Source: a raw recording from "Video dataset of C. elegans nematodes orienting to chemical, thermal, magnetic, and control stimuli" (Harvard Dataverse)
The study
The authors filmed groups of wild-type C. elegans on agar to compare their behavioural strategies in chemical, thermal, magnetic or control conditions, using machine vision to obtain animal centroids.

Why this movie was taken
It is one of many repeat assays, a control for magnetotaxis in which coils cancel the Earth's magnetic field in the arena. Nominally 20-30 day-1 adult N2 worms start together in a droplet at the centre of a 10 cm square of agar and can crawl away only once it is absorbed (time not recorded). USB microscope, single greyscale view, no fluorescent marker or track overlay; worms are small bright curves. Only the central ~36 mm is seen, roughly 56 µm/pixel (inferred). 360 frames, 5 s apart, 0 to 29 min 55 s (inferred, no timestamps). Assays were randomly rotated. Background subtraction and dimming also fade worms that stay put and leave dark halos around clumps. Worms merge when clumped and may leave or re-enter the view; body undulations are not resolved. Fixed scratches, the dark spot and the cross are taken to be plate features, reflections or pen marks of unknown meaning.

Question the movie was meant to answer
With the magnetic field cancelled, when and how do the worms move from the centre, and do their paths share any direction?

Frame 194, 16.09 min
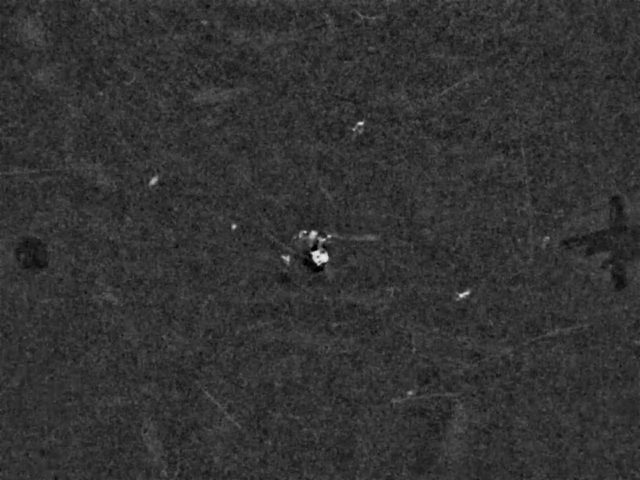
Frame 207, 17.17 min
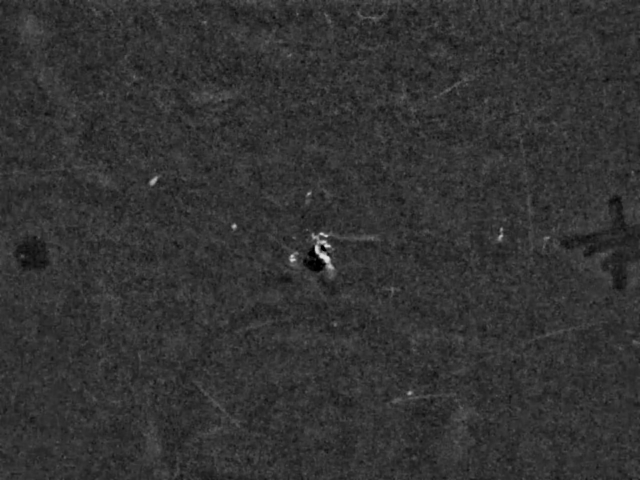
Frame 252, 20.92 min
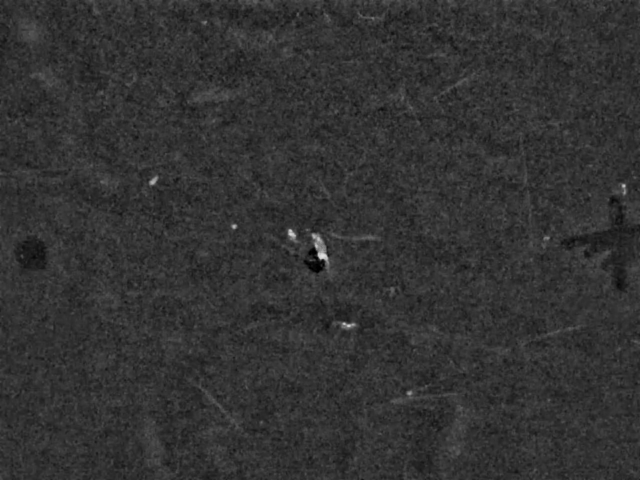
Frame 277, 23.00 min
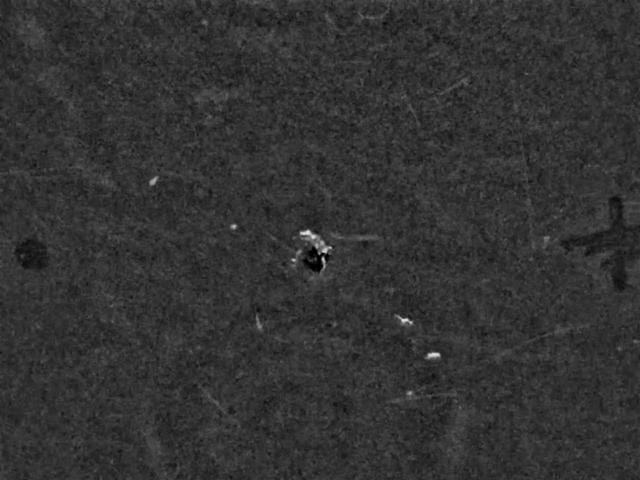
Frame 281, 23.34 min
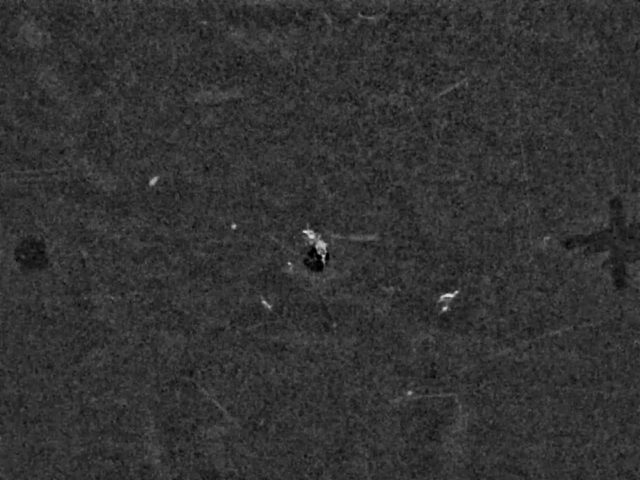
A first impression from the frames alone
A worm's visibility seems to depend on its body orientation, so some headings may be under-detected. Worms lying roughly along the axis from the dark spot to the cross usually look bright and thick (15.34, 19.59, one of the pair at 23.00, 27.34 and two at 29.00 min). Worms lying across that axis are often thin and faint (17.09, the third traveller at 23.00, the opposite runner at 27.34-28.00, the fresh leaver at 27.42-28.00 min). Directional lighting or video line processing could cause this. It matters because a centroid tracker would lose animals more often on one axis, creating or hiding an axial heading bias, and because several 'fadings' in the notes may be turns into the faint orientation. The dependence is an impression from sampled frames; speed or background subtraction could contribute.

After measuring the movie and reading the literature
Side lighting probably dims worms by body direction
In five of six films checked, a crawling worm looks about 1.3 to 2 times brighter when it travels along one axis of the picture than across it, probably because light comes mainly from one side, so a worm that seems to fade may simply have turned.

What could not be tested comes first: the lamp is neither visible nor documented, raw video was unavailable, and the authors' tracker output was not open to me. The pattern is seen; its cause is inferred.

The first reader suspected that worms lying along the spot-cross axis look bright and worms across it faint. Measurement agrees. I took each isolated worm's orientation from its displacement and summed its light in a fixed disc, including frames where detection failed. In NOFIELD_10, left-right headings gave a median of 7492 units and up-down headings 4518, a ratio of 1.66 (1.37-2.06). Within tracks the modulation is 0.27 against a null limit of 0.14; 7 of 9 tracks with both headings agree and 2 do not. One animal fades on turning upright and brightens on turning back. Speed, place and time leave it at 0.26, but most brightness variance remains unexplained.

The effect is present in 5 of 6 movies. LINMTX_2 fails the within-track null and split-half prediction. Noise is isotropic, and artificial worms of equal brightness measured equally at all angles, which clears my photometry but not upstream encoding. The most telling comparison is CURRENTCTRL_4, one movie, where the bright axis is vertical while cross and spot keep their places. A second sign is a faint displaced copy of the worm, perpendicular to the bright axis and on the same side whichever way the worm crawls: below in the three NOFIELD movies (28:0, 86:14, 38:9), left in CURRENTCTRL_4 (43:3). Two movies do not support it: CURRENTCTRL_7 (1:1), despite a strong brightness effect, and LINMTX_2 (3:9 from four tracks). One-sided light explains both signs where both occur; I put it at 85%.

The claim that tracking is biased is only conditional. With my low cut, dropouts do not differ reliably by heading in any of six movies. Cuts at peak 30-40 shift the headings by at most 0.02; a cut at 80 shifts them toward the bright axis by 0.06-0.15 in 5 of 6. Where the authors' cut lay is unknown.

Worm trackers are known to use intensity thresholds and to need even light; the nearest paper I opened, PMC7970311, says so without, in the passages read, measuring body angle. The preprint could not be opened. The result is an imaging caution, not worm biology: some apparent fadings in this movie are turns.

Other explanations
Fixed camera, interlacing or video-line processing (about 6%): noise autocorrelation is equal in x and y and the axis turns 90 deg in CURRENTCTRL_4; but that is one movie of six, so a different camera set-up there is not excluded. Dataset processing or my code (about 4%): 1,500 equal-brightness synthetic worms added to the processed background gave modulation 0.004-0.005. That tests my photometry, not the upstream encoding, background subtraction or highlight compression; compression of highlights should shrink the effect (inference). Speed, dwell or position (about 3%): adjusted amplitude 0.26, effect present at all speed cuts. In CURRENTCTRL_4 this control is weaker: adjusted amplitude 0.16, first harmonic 0.16, angle-only R2 0.07, equal to the other covariates. A few bright worms that happen to crawl along the axis (about 1%): the effect is within tracks in 5 of 6 movies. Magnetic condition (about 1%): the two current controls differ in axis, and NOFIELD and CURRENTCTRL_7 agree.

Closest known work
Nearest opened: PMC7970311, a low-cost C. elegans tracker using USB microscopes: calls uniform lighting of paramount importance and says the onboard top LEDs give very poor contrast; it does not, in the passages read, measure contrast against body angle. PMC2373883 (opened), Parallel Worm Tracker: transmitted or oblique (dark-field) light and an intensity threshold; no orientation bias in the passages read. PMC6467411 (opened by keyword; abstract): lighting changes cause segmentation errors; no orientation match. PMC5898907 (opened, no match for lighting words) and PMC4525075 (opened, lighting matches concern neuron imaging): magnetotaxis papers. PMC5468257 (not opened, abstract): orientation-dependent dark-field signal, in X-ray. What is left as new is only the size and axis of the effect in these files.

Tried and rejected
Line processing, measurement artefact (injected worms), speed, position and time. Peak-aligned mean patches blurred the second image to a shoulder, so secondary peaks were counted and then restricted by heading, because the first count could have included dim parts of the body. Ridge analysis of NOFIELD_8 is diluted by noise (19,834 ridges, amplitude 0.11). Dropout clustering by heading: the CI touches or spans zero in all six movies. My earlier count of 5 of 5 other movies is withdrawn: LINMTX_2 failed split-half.

